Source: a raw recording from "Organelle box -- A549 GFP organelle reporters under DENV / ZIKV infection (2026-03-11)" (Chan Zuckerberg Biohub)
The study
Live A549 human lung adenocarcinoma cells, each well carrying one GFP-tagged organelle marker, were imaged in 3D every 6 h on a spinning-disk confocal, in two uninfected replicate wells and in wells given Dengue or Zika virus. The collection allows organelle reporters and cell shape to be compared between infected and uninfected cells.

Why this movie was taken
It is one uninfected control field (well A3), one of 17 control fields with this marker from wells A3 and B3; 9 Dengue and 9 Zika fields share its layout and fixed contrast. Left panel: GFP-tagged PNPLA2, a marker for lipid droplets, as a maximum projection that may not span the cells' whole depth, shown reduced in size with gamma 0.7; the brightest parts can saturate. Right panel: label-free phase of the same field, one plane, reconstructed from brightfield. Both are grey; 0.353 µm per pixel. Only 4 frames, at 0, 6, 12 and 18 h after the first frame, so cells can move, divide or detach unseen between frames. No correction for bleaching, drift or focus was added. The field was not chosen for what it shows and may be uneventful.

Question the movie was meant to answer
Without virus, how do the PNPLA2-GFP signal and the cells' number, shape and position compare across the 18 h, as a baseline for the infected wells?

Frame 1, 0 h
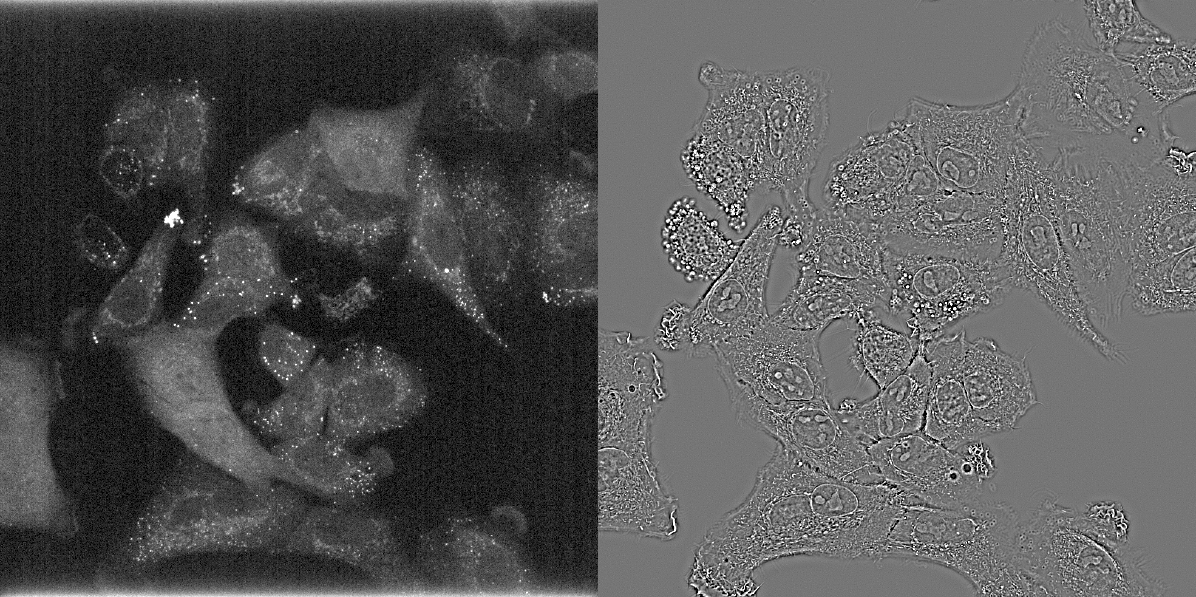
These A549 cells are lung adenocarcinoma cells, related to alveolar type II epithelium, growing as a gapped, partly joined sheet that covers about two thirds of the ground. PNPLA2, also called ATGL, is the lipase that starts triglyceride breakdown. In other cells it reaches the droplet surface from the ER (PMC6439276), and cofactors such as ABHD5 and G0S2 set its activity, so GFP puncta report where the enzyme sits rather than how fast fat is burned. Flaviviruses are known to draw on lipid droplets for energy and assembly (PMC9604050); this uninfected field shows how much the marker and cells vary without virus.

At the start the population is already mixed. Many cells carry small puncta, probably PNPLA2-coated droplets, often toward the cell margin, over a fainter perinuclear haze that may be ER. A few cells, including the large curved patch, whose two nuclei make it probably two cells, and its neighbours across the gap, instead glow smoothly with few puncta, even over the nucleus. That suggests a large soluble pool from higher expression, few droplets or some cleaved GFP.

Most cells are spread and attached, with clear nuclei and nucleoli. Three cells are rich in coarse vesicles: a rounded one, its neighbour above and a flat one in the middle of the sheet. They are also the dimmest for PNPLA2-GFP, with little beyond a perinuclear network or nuclear rim and some puncta. Their vesicles could be stress vacuoles, or droplets that have too little tagged enzyme to show a coat. Other vesicle clumps, at the tips and edges of brighter cells, do coincide with bright GFP clusters.

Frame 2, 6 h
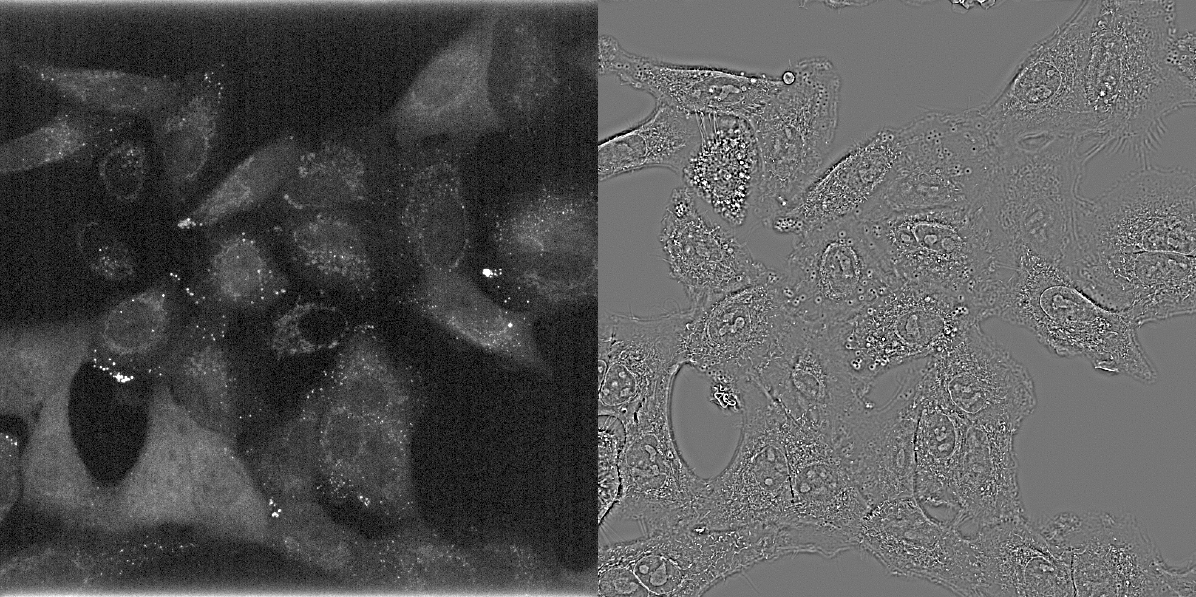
The sheet is reorganising by migration and spreading, and cells now cover about three quarters of the ground. The smoothly glowing cells at the left edge and those of the curved patch have met below, closing open ground down to an oval gap. A border is now visible between the two nuclei of the curved patch, so these are two cells, perhaps sisters sharing high expression. Their glow stays diffuse with few puncta, so this state has lasted at least 6 h.

The rounded, vesicle-packed cell has probably re-spread, since a flatter, equally dim cell with similar sparse puncta sits in its place, while its dim neighbour above has contracted and remains packed with vesicles. Their unusually low PNPLA2-GFP helps to recognise both cells. If these identities hold, the rounded state is reversible and need not mean dying.

The elongated cell beside them has probably shortened and moved toward the gap, where bright puncta now line its edge. The crumpled clump beside these puncta is probably debris or shed membrane, and lacks bright PNPLA2. A vesicle clump at the tip of another elongated cell does coincide with a bright GFP cluster, so some vesicles probably carry PNPLA2. Elsewhere puncta remain mixed, though strong puncta are fewer than at the start. Spindle-shaped cells have entered at the upper left, so a change in cell count need not mean division.

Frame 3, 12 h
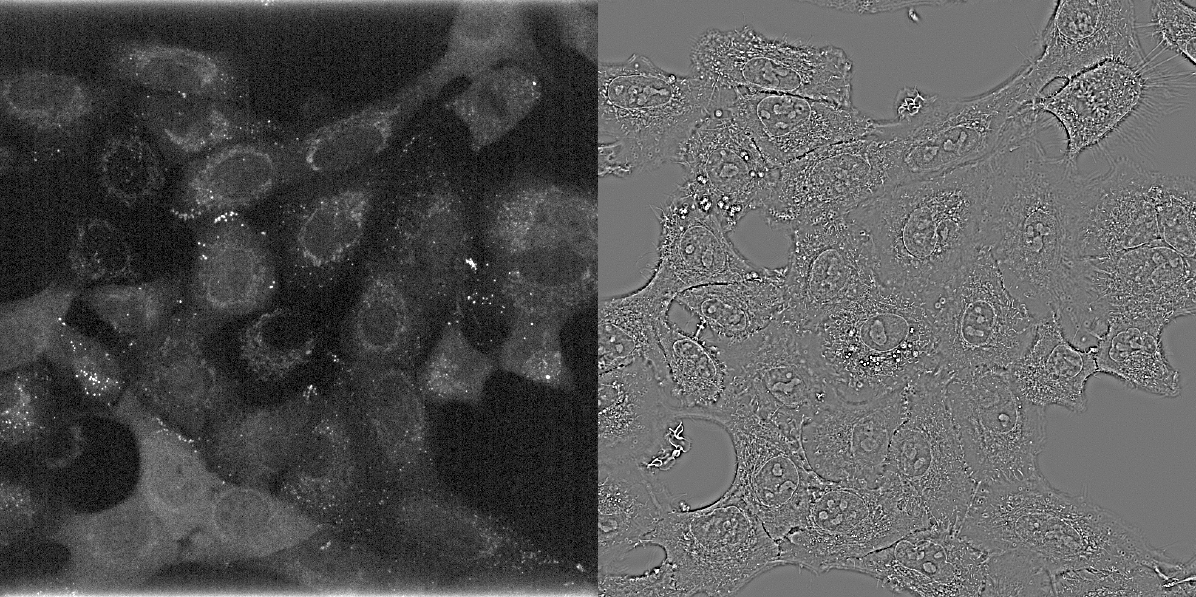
The sheet has probably added cells by division as well as migration. Near the right-hand open ground, where one moderately glowing cell lay, two smaller cells of similar brightness now meet at a narrow contact. Above the left gap, where one cell lay, two cells of similar diffuse brightness face each other across a small cleft, joined by a short strand about 5 µm long that may be a late cytokinetic bridge. Daughters share cytoplasm, so similar glow fits division, although the strand could be a retraction fibre and incoming cells could look alike. One of this left pair holds most of the bright puncta, so droplets may be shared unequally.

At upper right a cell has contracted, anchored by retraction fibres. It is dimmer than the glowing cell beside it, so the two are not a matched pair. No nuclear outline is clear, and an irregular central region excludes GFP, so it may be entering mitosis.

The contracted vesicle-packed cell at upper left has flattened, with its remaining coarse vesicles gathered mainly at one margin, which strengthens the case for a reversible state. It and its dim neighbour still have the faintest PNPLA2-GFP.

Smoothly glowing cells at lower left keep their diffuse pool, now for 12 h, and faint rims ring several of their nuclei. Perinuclear haze is visible in many cells, consistent with PNPLA2 in the ER, but is not clearly stronger than at the start. The left gap has rounded as glowing cells withdrew from its left side. Punctate cells now sit there, so local signal changed largely through cell rearrangement.

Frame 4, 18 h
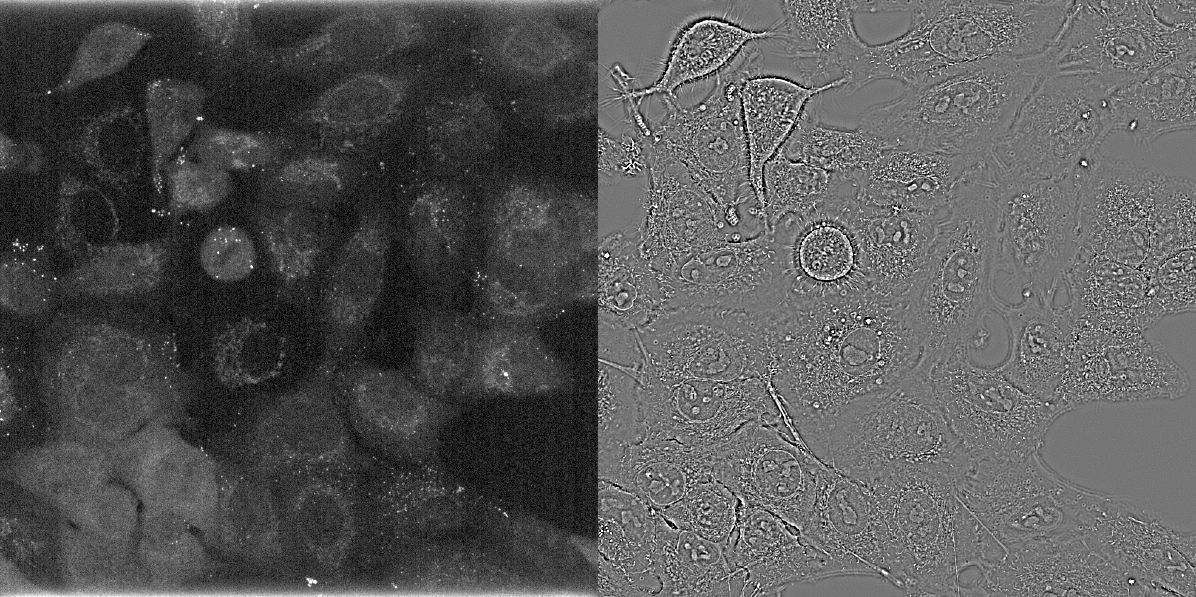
The sheet now shows its clearest evidence of division. Near the closed upper-left gap, where a flat cell with similar puncta lay 6 h earlier, a cell has rounded up on a fringe of retraction fibres. An oblique band in its middle excludes PNPLA2-GFP, as a metaphase plate of condensed chromosomes would. Its diffuse pool fills the rest, and puncta persist, so entering mitosis need not disperse them. Rounding also thickens the cell, so its brightness need not mean more protein. Just above it, two small, similarly bright cells abut and may be recent daughters.

Migration and spreading have closed both left gaps, and cells cover about nine tenths of the ground. The smoothly glowing patch is now a compact cluster with about five nuclei, parted in places by narrow clefts, whether by division or gathering. The right-hand pair has flattened into the sheet.

The central vesicle-rich cell keeps its reticular perinuclear PNPLA2 while its vesicles are fewer and more scattered, without matching GFP rings. Its GFP is among the faintest in the field, as in the two dim cells at upper left, so the missing rings may reflect little tagged enzyme rather than uncoated vesicles. Two tapered, contracted cells have appeared at upper left. Large bright punctate clusters are fewer, though many small puncta remain and focus or bleaching could contribute; uninfected cells thus provide a moving baseline.

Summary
Without virus, A549 cells kept filling open ground by spreading, migrating and probably dividing, while PNPLA2-GFP, the tagged triglyceride lipase, kept several distributions. At 0 h, many cells in a gapped sheet carried puncta, probably PNPLA2-coated droplets, often at their margins. Others showed perinuclear haze, probably ER, or a smooth glow suggesting a large soluble pool. Three cells rich in coarse vesicles were also the faintest for PNPLA2-GFP. By 6 h, spreading and incoming cells had reshaped the left side; one rounded vesicle-rich cell had apparently flattened while its neighbour contracted. At 12 h, two pairs of similar cells, one joined by a strand, suggested recent divisions, and a contracted cell may have been entering mitosis. By 18 h, the left gaps had closed, although ground at lower right stayed open. One rounded cell excluded GFP from a central band, probably a metaphase plate, while keeping its diffuse pool and some puncta. Smoothly glowing cells persisted at lower left. Large bright clusters became fewer, but a redistribution of the enzyme cannot be separated from focus, bleaching or cell turnover. Puncta locate PNPLA2; they do not measure lipolysis.

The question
The movie answers partly. Coverage rises from about 67% to 76, 85 and 92% of the field, and nuclei from roughly 32 to about 42, although arrivals and divisions cannot be separated; the rounded cell at 18 h is the best evidence for division. Shape varies throughout: flat cells dominate, with a rounded vesicle-packed cell at 0 h, contracted cells at 6 and 12 h, and tapered cells at 18 h. Positions change too much for most identities to be certain. PNPLA2 stays mixed. Perinuclear haze shows no clear lasting rise. Strong puncta fall from about 230 to 110, mostly in the first 6 h and not steadily, and typical cell GFP falls by about a fifth. Three other control fields do not all share these declines, so they are not a general time course. Rounding, vesicles or dim puncta alone therefore would not indicate infection. One field cannot set the normal range; the other control fields are needed.

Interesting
1. Smoothly glowing cells stay grouped at lower left for 18 h. They may be relatives inheriting high expression or few droplets, or the tag may be cleaved. Persistence of the group is likely; its cause is uncertain. Lineage tracking every 10 minutes, neutral-lipid dye and a GFP blot would separate these.

2. Coarse vesicles are prominent in the three cells with the least PNPLA2-GFP, and mostly lack matching rings there, while vesicle clumps at some brighter cells' edges carry bright GFP. They could be endosomes, lamellar bodies (though A549 cells formed these only after weeks of quiescent culture, PMC5085087), or droplets spared where tagged lipase is scarce; in another cell line, raising PNPLA2 together with ABHD5 left few droplets (PMC7316345). The association is clear here but rests on three cells, and endogenous enzyme is unseen. Dextran uptake, LAMP1 and neutral-lipid dye scored against GFP level would test this.

3. Large bright clusters decline as this sheet fills. Crowding or medium depletion might favour droplet consumption or PNPLA2 return to the ER, but another control field that filled to about 84% kept its bright puncta, which weakens both ideas. Confidence is low. Full-depth stacks with lipid dye, varied density, fresh medium and the human PNPLA2 inhibitor NG-497 (PMC9011347) would test this.

